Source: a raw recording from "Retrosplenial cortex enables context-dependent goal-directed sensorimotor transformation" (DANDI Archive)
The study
Thirsty head-fixed mice learn to lick for water within 1 s of a 3 ms single-whisker deflection, but only during one of two background noises, which alternate every 20 trials. Licking after a 10 ms tone is always rewarded. The authors ask how context changes cortical activity flow from sensation to movement.

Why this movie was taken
One of many sessions, from indicator mice and calcium-insensitive controls; the excerpt was not chosen for its content. Awake mouse RD049, left dorsal cortex, widefield through cleared skull; single cells unresolved. GCaMP6f in layer 2/3 excitatory neurons (line inferred): brighter means more population calcium, but blood volume and movement also alter brightness. One dF/F panel, each pixel's 25th percentile subtracted, black -2.5%, white +5.6%; no haemodynamic correction. Anterior right, lateral up, midline bottom; top right corner is outside the brain. 200 frames, 0-29.85 s, 15 raw frames averaged each (0.15 s); pixels 27.8 µm. Pink noise (whisker rewarded). Events: 2.9 s whisker, lick ~3.3 s, water; 12.0 s no stimulus, lick ~12.7 s, no water; 19.0 s tone, lick ~19.4 s, water. Approximate positions (x,y %): whisker S1 (36,42), S2 (34,26), auditory (26,18), tongue/jaw S1 (61,41), M1 (74,52), anterolateral motor (80,66), whisker motor (70,81), retrosplenial (43,90).

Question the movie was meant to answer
Does brightness change around each trial and lick, where and when, and do the trials differ?

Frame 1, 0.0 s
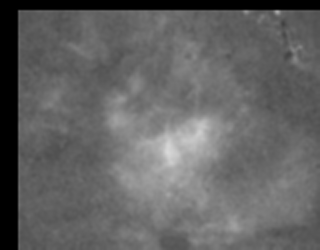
The dorsal cortex of one hemisphere is being filmed in an awake, thirsty mouse. Its layer 2/3 excitatory neurons probably carry GCaMP6f, so each area's brightness reports pooled calcium, mixed with blood volume and movement. A whisker deflection normally reaches whisker S1 through brainstem and thalamus within tens of milliseconds, then spreads to S2 and whisker motor cortex. A tone instead enters through auditory cortex, and licking engages the tongue/jaw and anterolateral motor areas. The pink noise makes the whisker worth licking for, so the experiment asks how context shapes the route from sensation to movement. With 0.15 s per frame, much of the fast relay order will blur together.

No stimulus has come yet, but the cortex is not silent. The strongest signal lies medial and anterior to whisker S1, in two joined patches toward and just medial to tongue/jaw S1, probably limb and trunk somatosensory cortex. Weaker patches mark whisker S1 itself, while auditory and most frontal motor areas sit closer to their own low baseline. This could be spontaneous activity, or feedback from posture, limb or whisker movement; a haemodynamic contribution cannot be excluded. It warns that later responses must be judged against a fluctuating background.

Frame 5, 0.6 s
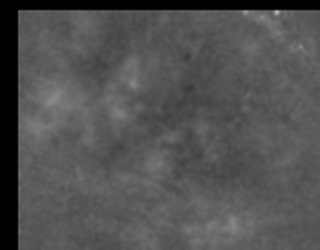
The burst of activity in the probable limb and trunk somatosensory cortex ends before any stimulus arrives. It first broadens posteriorly and medially at about 0.2 s, then weakens everywhere and is nearly gone by 0.6 s, leaving a faint remnant. A collapse over roughly 0.4 s suits neurons that have stopped firing together while GCaMP6f releases its calcium; blood-volume changes usually take longer, so they are a less likely main cause, though movement could contribute. The burst was probably a brief spontaneous event or feedback from a small body movement.

The rest of the cortex does not follow in step. Much of the frontal motor cortex also settles lower, but small patches persist in and just lateral to whisker S1, and a posterior area, probably visual cortex, becomes modestly stronger. A weak medial frontal patch near whisker motor cortex stays put. Such area-specific timing argues against a purely global brightness shift.

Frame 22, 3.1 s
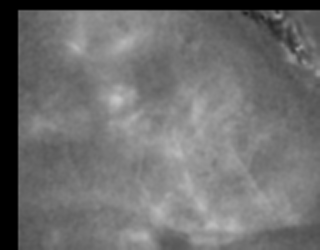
Whisker S1 now responds to the deflection at 2.9 s. A compact patch lights up there at 3.0 s, one frame after the cortex had been at its dimmest, as expected when thalamic input drives a local layer 2/3 population. A second patch appears lateral to S2 in the same frame, with a weaker rise around auditory cortex. The brain edge is still steady, so displacement does not explain them. Whisker S1 is stronger still by 3.1 s. All this precedes the detected lick at about 3.3 s, but at this frame rate the order of S1 and its partners is unresolved.

The brain moves at 3.1 s, when fringes open along its outer edge and midline. Cortex along the midline, including medial frontal cortex, brightens only in that frame, together with vessels there, so this rise cannot be read as spread to motor areas.

Ongoing activity had already changed before the stimulus. Limb/trunk cortex fell lowest near 1.1 s, a patch lateral and anterior to whisker S1 rose from 1.5 s, then limb/trunk and frontal cortex recovered broadly by 2.2 s. The widespread brightness is therefore not all whisker-evoked.

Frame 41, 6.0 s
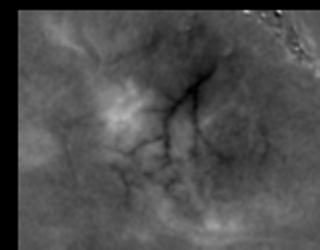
The whisker response is brief, and the orofacial response to the lick is hardly longer. Whisker S1 has lost its patch by 3.6 s. Cortex at tongue/jaw and limb S1 peaks at the lick (3.3 s), then tongue/jaw S1 drops to under a third by 3.6 s. Only a medial frontal strip along the midline stays bright, to about 5.4 s, while the brain is displaced. A calcium-insensitive mouse from this study brightens there around licks as well, so the strip cannot be credited to motor neurons.

A slow, wide brightening follows from 3.9 s, which lower blood volume could produce. On top of it, whisker S1 brightens at 4.8 s and a much stronger burst fills limb/trunk cortex at 4.8–5.1 s, with no stimulus scheduled. Its speed and size suggest calcium, probably from body movement. By 6.0 s limb/trunk has faded, while whisker S1 is bright, possibly from whisking, and a posterior, probably visual, patch has appeared.

A blood response now overlaps this. A branching vessel, probably a middle cerebral artery branch, darkens laterally from about 4.9 s, then along finer medial branches by 5.6–6.0 s. Dilating arteries hold more light-absorbing haemoglobin, and an onset about 1.6 s after the lick fits functional hyperaemia. The surrounding dimming therefore need not mean silenced neurons.

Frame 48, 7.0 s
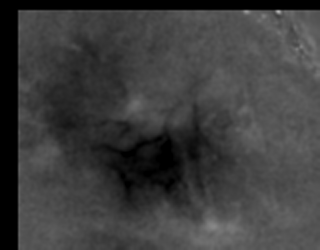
The blood response moves out of the large artery and into the tissue it probably supplies. The lateral trunk, already past its darkest, stays dark until about 6.2 s, then pales until it almost vanishes by 7.0 s, as if returning toward resting calibre, and the cortex beside it and frontal cortex brighten again. The finer medial branches stay dark, and from 6.6 s the limb/trunk cortex between them dims sharply. That area burst at about 5 s, so a blood-volume rise about 2 s later suits local functional hyperaemia; the burst, as well as the lick, may therefore have driven the vessels.

Most of this dimming takes only 0.3–0.4 s, which suggests that falling calcium adds to it, since whisker S1 loses its activity at the same time, shrinking to a small anterior spot. Quieter neurons and more haemoglobin cannot be separated here. Cortex posterior to whisker S1 also darkens by 7.0 s, while the medial frontal patch persists, though weaker.

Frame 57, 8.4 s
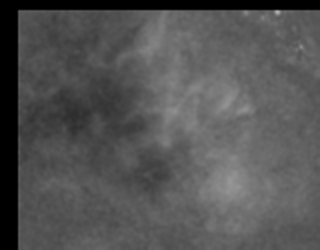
The blood response recedes, and new activity arises in orofacial cortex with no scheduled event. The fine medial branches pale from 7.2 s and are almost lost by 7.8 s, as expected if the arteries relax back toward resting calibre and haemoglobin leaves the limb/trunk cortex. That tissue recovers more slowly, with a dim core still present at 8.4 s. Cortex just posterior to whisker S1 instead becomes darkest at 7.7–8.0 s, without a clear dark artery, so quieter neurons may contribute. By 8.0 s several lateral vessels look brighter than the tissue around them while the brain edge is steady, which suggests constriction below their earlier calibre, a post-dilation undershoot.

Cortex around and lateral to tongue/jaw S1 brightens from 7.5 s, spreads posterolaterally by 8.1 s and weakens by 8.4 s. This could be calcium from mouth or face movement, but falling blood volume would brighten the same territory. Near whisker motor cortex, a diffuse patch appears by 8.4 s, after the more medial frontal patch fades; its speed favours calcium. Whisker S1 stays dim, so the new patch is not a shared whisker S1–motor burst.

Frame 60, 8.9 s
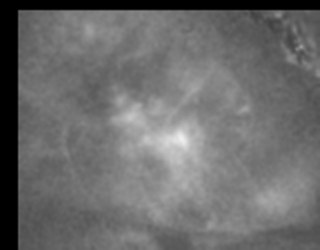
A new burst recruits limb/trunk somatosensory cortex and whisker S1 together, with no stimulus or lick scheduled. It starts at 8.6 s as a small focus in probable limb S1, with fainter spots near whisker S1, then by 8.7 s limb cortex brightens strongly and several separate patches light up in whisker S1. Recruitment within about 0.3 s, in a patchy pattern, favours calcium over a fall in blood volume. By 8.9 s the limb peak is slightly weaker but the activity has broadened medially, while the previously dim trunk core recovers least.

The brain edge holds still until 8.9 s. The midline begins to change at 8.7 s, but displacement cannot easily create such compact separate patches. The mouse probably made a body movement with whisking, and the burst could mix motor-related input with sensory feedback.

Frontal activity also switches site: the patch near whisker motor cortex fades by 8.6–8.7 s, and a more anterior medial frontal patch rises. Far lateral cortex, near auditory areas, brightens more weakly.

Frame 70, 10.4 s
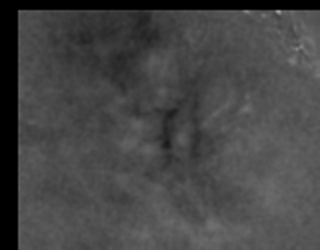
The body-related burst continues for over a second, passing through somatosensory cortex in stages, then ends abruptly. Limb S1 and a compact lateral focus in whisker S1 peak together at 9.0 s, just as the brain edge and midline are most displaced, so a body movement with whisking is likely. Limb S1 then weakens while the whisker focus lingers to 9.2 s. Activity rings the dim trunk core at 9.3 s, appears strongly at its posterior edge by 9.6 s and fills it at 9.9 s. That core could therefore still respond; its earlier dimness was probably quiet neurons, excess blood or both. By 10.1 s the trunk fades and a smaller focus remains in anterior limb cortex. This sequence probably reflects different body parts moving or being touched.

By 10.4 s the burst collapses and the midline fringes largely vanish, so the movement probably stops too. Fine vessels across limb cortex now stand out dark, about 1.8 s after burst onset, repeating the earlier delay and supporting functional hyperaemia. Cortex around auditory cortex and S2 also darkens. Falling calcium probably explains most of the 0.3 s collapse, with rising haemoglobin deepening it.

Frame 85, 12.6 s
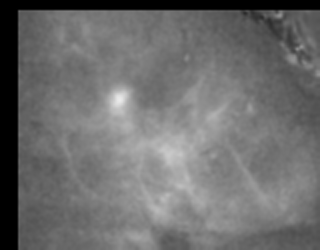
Whisker S1 becomes strongly active although no whisker stimulus was given, around a lick that will go unrewarded. Small foci appear there by 12.3 s, and by 12.6 s one compact lateral focus is very bright while limb/trunk cortex and medial areas brighten too. The mouse is probably whisking or touching something as it prepares to lick (detected at about 12.7 s). A bright whisker S1 therefore cannot by itself identify a deflection. The brain edge and midline shift at 12.6 s, so the fine vessel lines are suspect, but displacement hardly explains such a compact focus.

Before this, limb/trunk cortex completes its blood response: vessels and tissue are darkest at 10.8 s, then recover by 11.8–12.3 s, again fitting hyperaemia after the burst, with falling calcium probably contributing. Cortex near auditory areas brightens from 11.1 s and orofacial cortex by 11.8 s, before the trial time. Several vessels look bright at 11.8 s while the brain edge is steady, favouring constriction over movement for that undershoot.

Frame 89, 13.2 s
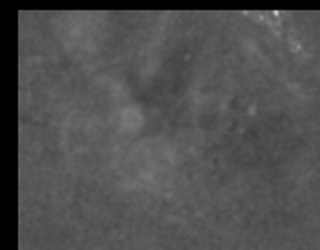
Without water, the activity around this lick ends within half a second. The compact lateral focus in whisker S1 stays at its peak at 12.8 s, just after the lick, with a smaller second focus medial to it. The brain edge has nearly realigned and most fine vessel lines are gone, so displacement did not create the focus. By 12.9–13.1 s activity shifts to the medial focus, while limb/trunk activity moves from an anterior site to probable trunk cortex. Different whiskers and body parts probably moved or were touched in turn.

Frontal motor cortex dims first, from 12.8 s, and by 13.2 s only a faint whisker S1 patch and weak far lateral signal stand out. Whisker S1 falls steadily from 12.8 to 13.2 s, which suits falling calcium better than slower blood volume.

Tongue/jaw S1 also fades over these frames, no faster than it did after the rewarded lick, so its duration does not separate the two. The clearer difference is mechanical: the brain was displaced for about two seconds around drinking, but only for a frame or two here. The long medial frontal brightness after the rewarded lick may therefore reflect that movement more than neurons, though one trial of each cannot establish it.

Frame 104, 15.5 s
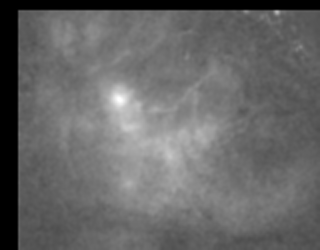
With no stimulus or trial-related lick listed, whisker S1 fires strongly again, joined by limb/trunk cortex and, more weakly, medial frontal cortex. By 15.5 s a very bright lateral focus, with a tail running medially, has replaced the faint patches of 15.0–15.3 s. That rise within one frame (0.15 s) favours calcium, probably from whisking with body movement. The brain edge moves only slightly here, so displacement cannot explain so compact a focus.

Smaller, separate episodes come first: a probable visual patch at 13.5 s, a streak lateral to tongue/jaw S1 at 14.0 s, then at 14.7 s paired spots near auditory cortex and a weaker trunk focus. These look like shifting spontaneous or movement-related activity.

Meanwhile a branching vessel turns brighter than the tissue around it from about 14.1 s, while the edge is steady, which favours constriction. Cortex lateral to whisker S1 was dim at 13.5–14.0 s, but no dark vessel phase is evident, so the earlier two-second dilation pattern does not clearly repeat.

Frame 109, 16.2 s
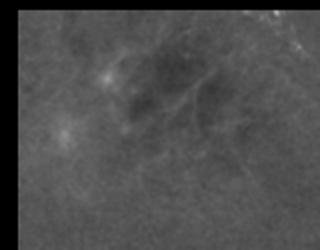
The shared burst breaks up from front to back, and what remains is handed to more posterior and lateral cortex. Medial frontal and limb/trunk cortex weaken by 15.6 s while the whisker S1 focus is still strong; that focus then collapses by 15.8 s, fast enough to suggest falling calcium. By 15.9 s activity forms an arc along the posterior border of whisker S1, reaching laterally past a new focus near S2. Its medial limb fades first, leaving that focus at 16.2 s. This could be spread from S1 to S2 or recruitment of different whiskers. A separate posterior patch, probably visual, grows from 15.9 s.

Anterior whisker S1 and cortex lateral to tongue/jaw S1 darken sharply between 16.1 and 16.2 s. Quieter neurons probably explain much of this, since no darkened artery accompanies it, though blood volume could contribute. The branching vessel stays relatively bright, but part of its contrast now comes from this dimming tissue, so it is weaker evidence of constriction.

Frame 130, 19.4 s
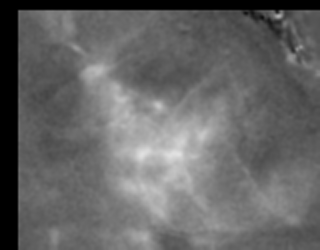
Whisker S1 and limb/trunk cortex fire together largely before the tone at 19.0 s, so much of the activity around this lick (~19.4 s) is not evoked by sound. Whisker S1 holds only faint patches at 17.7–18.3 s, then by 18.8 s a very bright focus, while M1 and anterolateral motor cortex darken until 19.1 s. Whisking and body movement probably drive the burst; the frontal dip could be quieter neurons, more blood or a slight brain shift, since a medial vessel there darkens too.

A new patch appears at 19.2 s at the far lateral edge of auditory cortex, just after the tone. The brain edge is still steady, so this is the best candidate for a sound response. It is one trial, and similar spots near there came without a tone at 14.7 s. A rounder patch between auditory cortex and S2 was already faintly present at 18.8 s, so the tone did not start it. By 19.4 s it is brighter, limb/trunk cortex is broadly active and the whisker focus has faded, but the brain is now clearly displaced, which also makes the medial frontal recovery suspect.

Earlier, the branching vessel stays bright at 17.0–17.9 s with the edge steady, strengthening the case for constriction. This is about 2 s after the 15.5 s burst, when dilation was expected, so that pattern is not universal.

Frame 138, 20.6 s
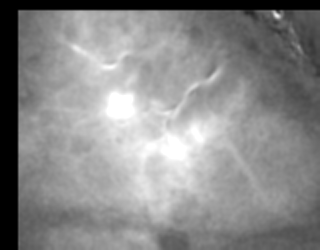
Cortical activity continues well past the rewarded lick, and a cortex-wide brightening joins it. Whisker S1 fires in two pulses: one compact focus peaks at 19.5 s and subsides by 19.8–20.1 s, then the same site rekindles at 20.4 s and reaches the display maximum at 20.6 s. Such a local, fast rise favours calcium, probably from whisking or face contact during drinking. Limb/trunk activity shifts toward anterior limb cortex by 19.8 s, persists more weakly, then surges alongside whisker S1.

Between 20.1 and 20.6 s almost the whole cortex brightens. A calcium-insensitive mouse from this study also brightens broadly about 1 s after its rewarded licks, so less haemoglobin probably lifts the background, though widespread calcium could contribute. Two lateral arterial branches sharpen into bright lines, but these have dark flanks and the brain stays displaced throughout, so the lines alone do not show constriction.

The patch between auditory cortex and S2 fades by 20.1 s while the edge remains displaced. Displacement alone is therefore a poor explanation for it. The medial frontal brightness, by contrast, follows the displaced midline and cannot be assigned to neurons.

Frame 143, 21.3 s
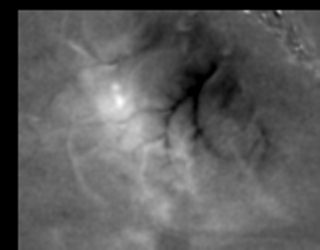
The artery over orofacial cortex swings into strong dilation, about 1.5 s after the rewarded lick. Its lateral trunk begins to darken at 20.9 s, branches toward whisker, limb and M1 cortex follow by 21.1 s, and the whole tree is darker again at 21.3 s. Wide trunks show haemoglobin best, so this visible order need not be the order of dilation. The delay matches the one after the first rewarded lick, whereas no dark tree followed the unrewarded one. A calcium-insensitive mouse shows a similar dimming there 1.5–2 s after rewarded licks, so this is probably blood rather than silenced neurons; drinking, arousal or the burst at 18.8–19.5 s could drive it. The edge shifts again, yet displacement cannot explain a uniformly dark tree with dimming around it.

Meanwhile the limb burst spreads across limb cortex at 20.7 s and moves posteromedially into trunk cortex by 20.9 s. Whisker S1 loses its focus then, and regains a smaller one by 21.1 s, probably from renewed whisking. By 21.3 s the cortex-wide brightening has gone. Falling calcium probably explains the fading trunk activity, whereas the dimming lateral to tongue/jaw S1 hugs the artery, so blood probably dominates there.

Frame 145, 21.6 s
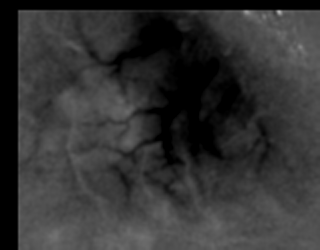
The arterial dilation is still growing and now reaches the smaller branches. The trunk and its branches beside tongue/jaw S1 merge into one region at the display floor, which exaggerates their width, while fine branches across whisker and limb/trunk cortex darken by 21.6 s. A second artery lateral to whisker S1 also darkens strongly, so the response spans several territories. The brain edge and midline realign meanwhile, which argues against displacement. Medial and posterior vessels that stay pale are probably veins, which usually change calibre less and more slowly.

Whisker S1 loses its paired foci by 21.5 s, within about 0.15 s, suggesting falling calcium after the burst. The wider dimming is strongest around the arteries, so haemoglobin probably dominates it, and activity in tongue/jaw S1 cannot be read here. Medial frontal cortex dims less. The size of this dilation could reflect the 18.8–19.5 s and 20.4–20.9 s bursts adding together, or continued drinking.

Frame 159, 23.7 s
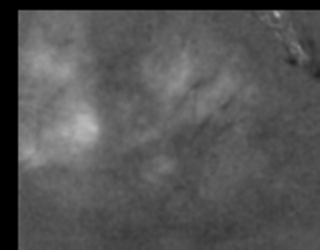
The arterial dilation reaches its widest extent around 21.9 s, then blood drains from lateral to medial, as it did after the earlier bursts. By 22.4 s the lateral artery and the cortex beside tongue/jaw S1 are clearing while limb cortex stays darkest; the trunk then narrows by 22.6 s. Most of the recovery comes between 22.6 and 22.9 s, leaving limb/trunk cortex dim longest. So fast and wide a rebound may include rising calcium as well as arteries returning toward resting calibre. No bright-vessel undershoot follows yet.

With the dimming lifted, local activity becomes readable again. Cortex lateral to tongue/jaw S1 brightens by 23.4 s, together with a brief patch in or near anterolateral motor cortex. Mouth or face movement, perhaps licking, is the likely source, though clearing blood could add to the former. By 23.7 s a compact posterior focus, probably visual, is strongest, with weaker posterolateral signal. It had glowed faintly at 22.4 s, before the edge shift seen at 23.7 s, so displacement is unlikely to create it. Whisker S1 stays quiet.

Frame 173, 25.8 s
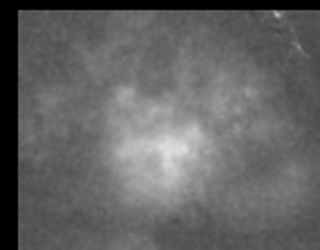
Activity builds in the posterior, probably visual, cortex, then appears in whisker S1 and later in limb/trunk cortex, with no stimulus or lick scheduled. The visual focus spreads medially and posteriorly by 24.0 s. Whisker S1 then fires a compact spot at 24.2 s while the visual area is still at its peak, so the two overlap rather than follow cleanly. By 24.4 s a weaker sheet reaches toward trunk cortex, and by 24.8 s the visual area dims. Whisker S1 rekindles along its posterior border at 24.9–25.1 s, then fades while a faint band extends to limb/trunk cortex at 25.5 s. This suits a spontaneous travelling wave, as seen in other mouse cortex, but the two whisker pulses also fit separate visual and body-related episodes.

The last step is much stronger: limb/trunk cortex ignites by 25.7–25.8 s, with medial whisker S1 and weaker frontal activity. So quick a rise favours calcium. The brain edge, steady since 23.9 s, realigns only then, so a body movement probably accompanies the burst, though displacement alone would not produce so broad a patch. The visual cortex falls below its surroundings at 25.1–25.4 s. The orofacial patch shrinks from 24.4 s without a darkened artery, probably because its neurons quieten.

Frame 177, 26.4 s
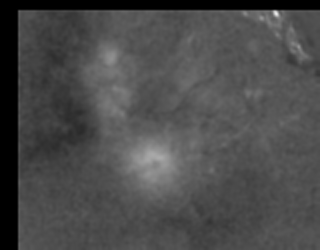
The broad body-related burst breaks up, and trunk cortex then re-ignites as a separate focus. Limb cortex dims from 25.9 s and the whole sheet is weak by 26.1 s. A compact patch then emerges in probable trunk cortex at 26.3 s and strengthens by 26.4 s while its surroundings keep fading. So local and quick a rise favours calcium, probably from a different body part moving or being touched.

Whisker S1 follows its own course. Foci near its posterior border persist as limb cortex fades, and from 26.1 s a new spot near S2 and auditory cortex joins them in a lateral band. No tone was given, so such a spot need not mean sound; whisking with S1–S2 spread is plausible.

Probable visual cortex darkens again from 26.1 s. It had already dipped at about 25.2 s, under a second after its own activity faded, and recovered during the burst. Two dips do not fit one delayed hyperaemic response, and no dark artery is clear, so quieter neurons are at least as likely. The brain has been displaced since 25.9 s, so the thin dark vessel beside tongue/jaw S1 is weak evidence of dilation.

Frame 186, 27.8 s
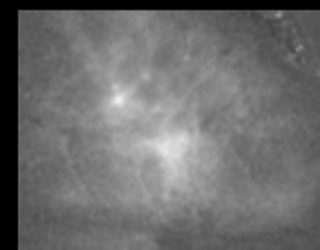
The cortex falls quiet, then swings into a widespread brightening that ends in a joint whisker S1 and limb burst, with no stimulus or lick scheduled. Trunk cortex collapses by 26.7 s. Whisker S1 outlasts it, rekindling along its posterior border at 26.9 s with a small spot lateral to tongue/jaw S1, before both fade by 27.0 s. Probable visual cortex stays dark until then and clears by 27.3 s, a time course that fits receding hyperaemia, perhaps helped by rising calcium.

Medial and limb/trunk cortex brighten diffusely from 27.3 s, and posterior medial cortex near retrosplenial joins by 27.6 s. Fine vessels look pale meanwhile and the edge is steady, so less blood probably contributes, as at 20.6 s. By 27.8 s a compact whisker S1 focus and limb cortex ignite, fast enough to favour calcium, probably with whisking and body movement. The edge shifts only then; its long steadiness beforehand suggests a changed resting position rather than continuous movement since 25.9 s.

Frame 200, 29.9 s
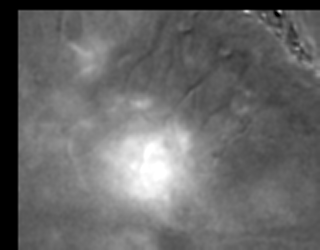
Limb/trunk somatosensory cortex fires a second, much stronger burst as the recording ends, with no stimulus or lick scheduled. The first burst peaks in limb cortex at 27.9 s, loses its whisker S1 focus by 28.1 s, then weakens in limb cortex by 28.5 s. Two foci reappear in limb cortex at 28.8 s and border a dimmer trunk core at 29.1 s. The core fills from 29.3 s, ignites by 29.6 s, saturates the display at 29.7 s and has begun to shrink by 29.9 s, repeating the edge-then-core order of 9.3–9.9 s. Successive body parts probably move or are touched; such speed favours calcium.

A patch near auditory cortex peaks at 29.7 s without a tone, so signal there does not by itself mean sound. Medial frontal cortex, raised at 28.4–28.8 s while the brain is displaced, fades as trunk cortex surges, while small whisker S1 spots return at 29.9 s.

Lateral vessels turn darker by 29.1 s, but the midline is displaced, bright and dark edges are paired and the cortex around the artery does not dim, so dilation is not established. Unscheduled bursts this large mean trial responses need averaging and movement records.

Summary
Sensory cortex receives touch and sound through the thalamus, and frontal areas help to organise licking. Layer 2/3 calcium reports this activity, while blood absorbs light on top of it. In this mouse, area-specific bursts came and went within tenths of a second, many without any scheduled event. Limb/trunk cortex was active at 0 s. Whisker S1 lit up at 3.0 s after the deflection, before the brain moved, and orofacial cortex peaked at the lick (3.3 s) and fell by 3.6 s. Medial frontal brightness lasted longer, but only while the brain was displaced. Unscheduled bursts at 4.8–5.1, 8.6–9.9, 15.5, 25.8, 27.8 and 29.6–29.9 s probably accompanied whisking or body movement, which commonly drives such fluctuations in awake mice (PMC8802326). Whisker S1 was also strong around the unrewarded lick (12.6–12.8 s) and the tone trial (18.8–20.7 s). Arteries darkened from 4.9 to 7.0 s and fine vessels at 10.4–10.8 s, which suits functional hyperaemia. From 20.9 s a much larger dilation hid orofacial cortex, peaking near 21.9 s and mostly clearing by 22.9 s.

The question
The movie answers this partly. Brightness does change around each event. Whisker S1 rises after the deflection (3.0 s), followed by orofacial cortex at the lick (3.3 s). The unrewarded lick comes with whisker S1, limb/trunk and orofacial activity that collapses by 13.2 s. In the tone trial, whisker S1 is bright before the tone (18.8 s), a patch at the lateral edge of auditory cortex appears at 19.2 s, before the brain moves, and activity lasts past 20.6 s. Both rewarded licks are followed about 1.5 s later by arterial dilation, and the unrewarded one is not. The trials therefore differ, but there is one of each. Unscheduled bursts (15.5, 29.7 s) are as strong, and movement, blood and 0.15 s frames obscure cause and order. Medial frontal signal is the least safe: it follows brain displacement, and midline and frontal regions also brighten in other mice with a calcium-insensitive label (PMC8285666). With only pink noise, context is untested.

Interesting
1. The artery over orofacial cortex dilated about 1.5 s after each rewarded lick (from 4.9 and 20.9 s), but not after the unrewarded lick. The same timing appears in another recording of this mouse and in a calcium-insensitive mouse, so I am confident of the dilation but unsure whether drinking, arousal or local activity drives it. Jaw and pupil tracking, haemoglobin-sensitive reflectance imaging and trials with water withheld would test it.

2. Trunk cortex twice ignited after activity at its borders (9.3–9.9 and 28.8–29.7 s). Successive body parts may move, or activity may spread locally. The order is clear; the cause is a guess. Body video and mapping by touch, then silencing the border, would separate these.

3. Activity appeared in probable visual cortex (23.7 s), then whisker S1 (24.2 and 25.1 s) and then limb/trunk cortex (25.8 s), perhaps as a spontaneous travelling wave. Confidence is low, because visual and whisker activity overlapped, there is one pass, and a body movement came late. Faster haemodynamically corrected imaging over many still periods would show whether the order and speed repeat.

